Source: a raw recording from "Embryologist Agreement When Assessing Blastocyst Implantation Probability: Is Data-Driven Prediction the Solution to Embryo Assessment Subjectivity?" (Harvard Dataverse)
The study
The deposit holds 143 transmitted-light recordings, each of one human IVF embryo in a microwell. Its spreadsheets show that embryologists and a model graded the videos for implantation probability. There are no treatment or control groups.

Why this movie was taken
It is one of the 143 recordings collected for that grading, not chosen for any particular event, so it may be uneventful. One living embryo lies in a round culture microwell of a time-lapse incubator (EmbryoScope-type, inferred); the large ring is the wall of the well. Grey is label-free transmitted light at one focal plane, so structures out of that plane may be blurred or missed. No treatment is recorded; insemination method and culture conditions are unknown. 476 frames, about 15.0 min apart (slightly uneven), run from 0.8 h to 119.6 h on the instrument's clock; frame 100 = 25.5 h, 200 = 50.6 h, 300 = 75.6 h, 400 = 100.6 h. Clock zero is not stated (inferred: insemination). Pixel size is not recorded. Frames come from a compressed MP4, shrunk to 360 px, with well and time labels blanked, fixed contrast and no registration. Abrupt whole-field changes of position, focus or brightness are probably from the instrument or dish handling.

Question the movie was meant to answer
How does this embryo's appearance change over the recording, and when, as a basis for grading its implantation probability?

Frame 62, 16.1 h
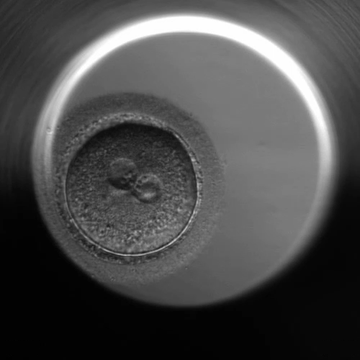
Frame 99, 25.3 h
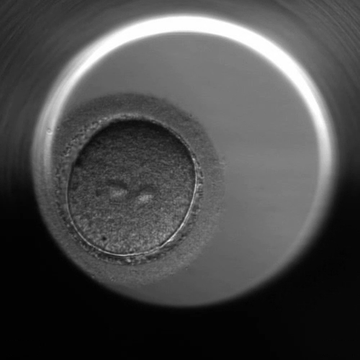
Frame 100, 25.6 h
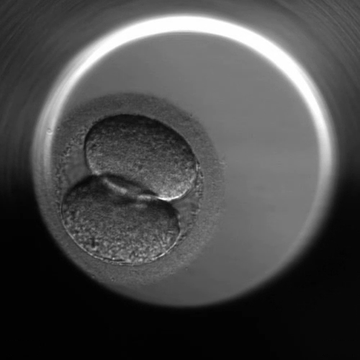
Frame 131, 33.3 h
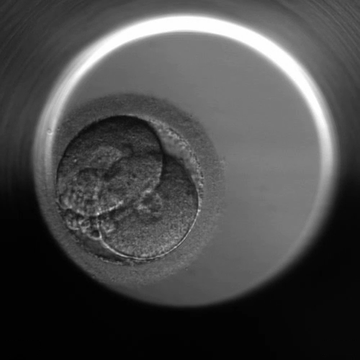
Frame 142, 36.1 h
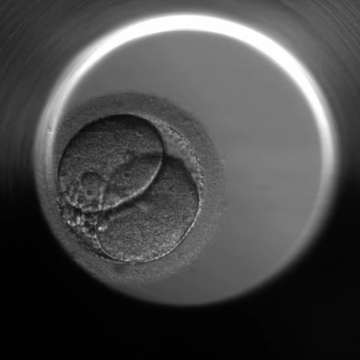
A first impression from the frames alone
Paired smooth patches mark the future first cleavage plane hours ahead. Two small smooth patches lie under the pronuclei by 21.1 h, before the pronuclei vanish at 22.3 to 22.8 h, and persist to 25.3 h. The line joining them has nearly the same tilt as the cleft at 25.6 h, and the cleft crosses about where they lay. In mammalian zygotes the parental genomes can stay in separate regions on a dual spindle, so two side-by-side organelle-poor zones lying in the division plane would fit (inference). Their presence before envelope breakdown does not fit a purely spindle origin; a pre-set organelle-free zone near the pronuclei or a refraction artefact of the pronuclei is possible. The notes rejected opposite spindle poles but left the patches unexplained.

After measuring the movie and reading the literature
Two smooth patches are probably the polar bodies
In this one human egg, two smooth spots that seemed to foretell the first division are most likely its two polar bodies seen out of focus, because one is there from the first frame and the second appears at about 2.7 hours, when the second polar body normally forms.

What cannot be tested comes first: one focal plane, no stain, and neither body could be followed after cleavage. That the patches are polar bodies is therefore inferred, about 80% likely, for one zygote of four examined.

What is seen: before cleavage two smooth bright spots, each with a dark band above, sit in the middle of the egg at scores of 39 and 43 against a control mean of 11 and maximum of 29. They are older than the first reader thought. Following the egg, the left spot is there at 0.8 h, though only slightly above null sites in frames 4-7. The right spot is at null level through frame 7 and clear by frame 9, about 2.8 h. Both then last through pronuclear growth, fading and mitosis to 25.3 h.

One body at the start and another added at about 2.7 h is the history of the first and second polar bodies. The second polar body is first seen at about 2.6-4.4 h in three of three other embryos and averages 3.6-4.0 h in print. This egg shows none on its rim; three of three others do, and none of those has the central pair. In SDYT_1492, polar bodies overlapping the egg look like pale patches inside it.

Several measurements go against this or weaken it. Dipole directions scatter (45-118° in single frames, against 82-90° for defocused debris). The left patch moved 17 px when the egg moved about 10, which needs a slight roll. The right patch shifted about 4 px and contrast rose when the pronuclei moved at frames 80-87, so they shape the image too. Cytoplasmic inclusions remain possible (12%).

A dual-spindle origin is not supported: the spots precede the pronuclei. The claim that they mark the cleavage plane is also weak. Patch line and cleft differ by 10-14°, which chance gives in about one case in seven to nine, although the cleft passes close to the spots. Rim polar bodies lay within about 40° of the furrow in two of three other movies and 96° away in the third. The general association is known: primate furrows usually form within 30° of the animal pole, and alignment with the polar axis has been scored in human zygotes.

Data handling: averaging did not create the patches, which show in single unprocessed frames. The still-frame excerpt did hide the early onset. Single-plane projection through the egg is the probable reason outside bodies look internal. Compression and shrinking may smooth texture, so 'smooth' is not evidence of missing organelles.

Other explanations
A. Cytoplasmic inclusions (vacuole or smooth-ER cluster), about 12%. FOR: long-lived smooth patches; BPKB_649 has an inclusion and a similar interior dipole score (42 at (241,210)). AGAINST: the second patch appears within about 30 min at the second-polar-body time; no polar body is seen elsewhere.
B. Lensing by the pronuclei alone, about 5%. FOR: bands adjoin the pronuclei; contrast and tilt change when the right pronucleus moves at frames 80-87. AGAINST: present before pronuclei and after fading.
C. Dual spindle or parental-genome zones, about 2%. FOR: two zones roughly along the cleft; dual spindles reported in bovine zygotes (abstract). AGAINST: present from 0.8 and 2.7 h and little changed in the last pre-cleavage frames; absent in 3 of 3 other zygotes.
D. Fixed optical or dish pattern, about 1%. AGAINST: the left patch moves with the egg in frames 1-3; the right one appears mid-movie; late-frame mean at the two sites is 0.9 and 4.2, within spatial SD 4.4.

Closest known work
Nearest, opened: PMC6814755 (passages). Macaque and baboon zygotes; furrows form within 30° of the animal pole, and polar bodies are drawn into the furrow and lie between daughter cells. One legend marks a second polar body as out of the focal plane. Same: polar body near first cleft, and the focal problem. Differs: species, ICSI, multiplane video.
PMC13221487 (opened, passages): human zygotes, 11 focal planes; cleavage plane scored against pronuclear and second-polar-body axes (73 of 103 fresh blastocysts CPPB aligned). Same: question of polar body position and first cleavage. Differs: cohort with live-birth outcome.
PMC11989818 (opened, passages): second-polar-body extrusion at about 3.6-4.0 h; 24 of 306 zygotes excluded for difficulty observing it. Same: timing, visibility. Differs: no cleavage-plane mapping in the passages read.
PMC8563290 (abstract only): bovine dual spindles; timing does not match.
LEFT AS NEW: nothing biological; only one example of how overlying polar bodies may look in a single-plane recording.

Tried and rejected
The circle fit in a check gave wrong centres and was not used; the rim-edge tracking in a check was unstable and was replaced by rim-annulus registration in a check (correlation 0.85-1.00). The ring centre printed in a check (124,204, r 75) lies at the edge of its radius search range, so its annulus follows the rim and zona only approximately. I first thought the patches were pronuclear lensing; the early frames refuted it as the sole cause. The dipole search in the other movies found mainly rim shading, plus interior inclusions in BPKB_649, so absence there rests mostly on inspection. The 143-movie angle correlation could not be run: only three other movies were available.

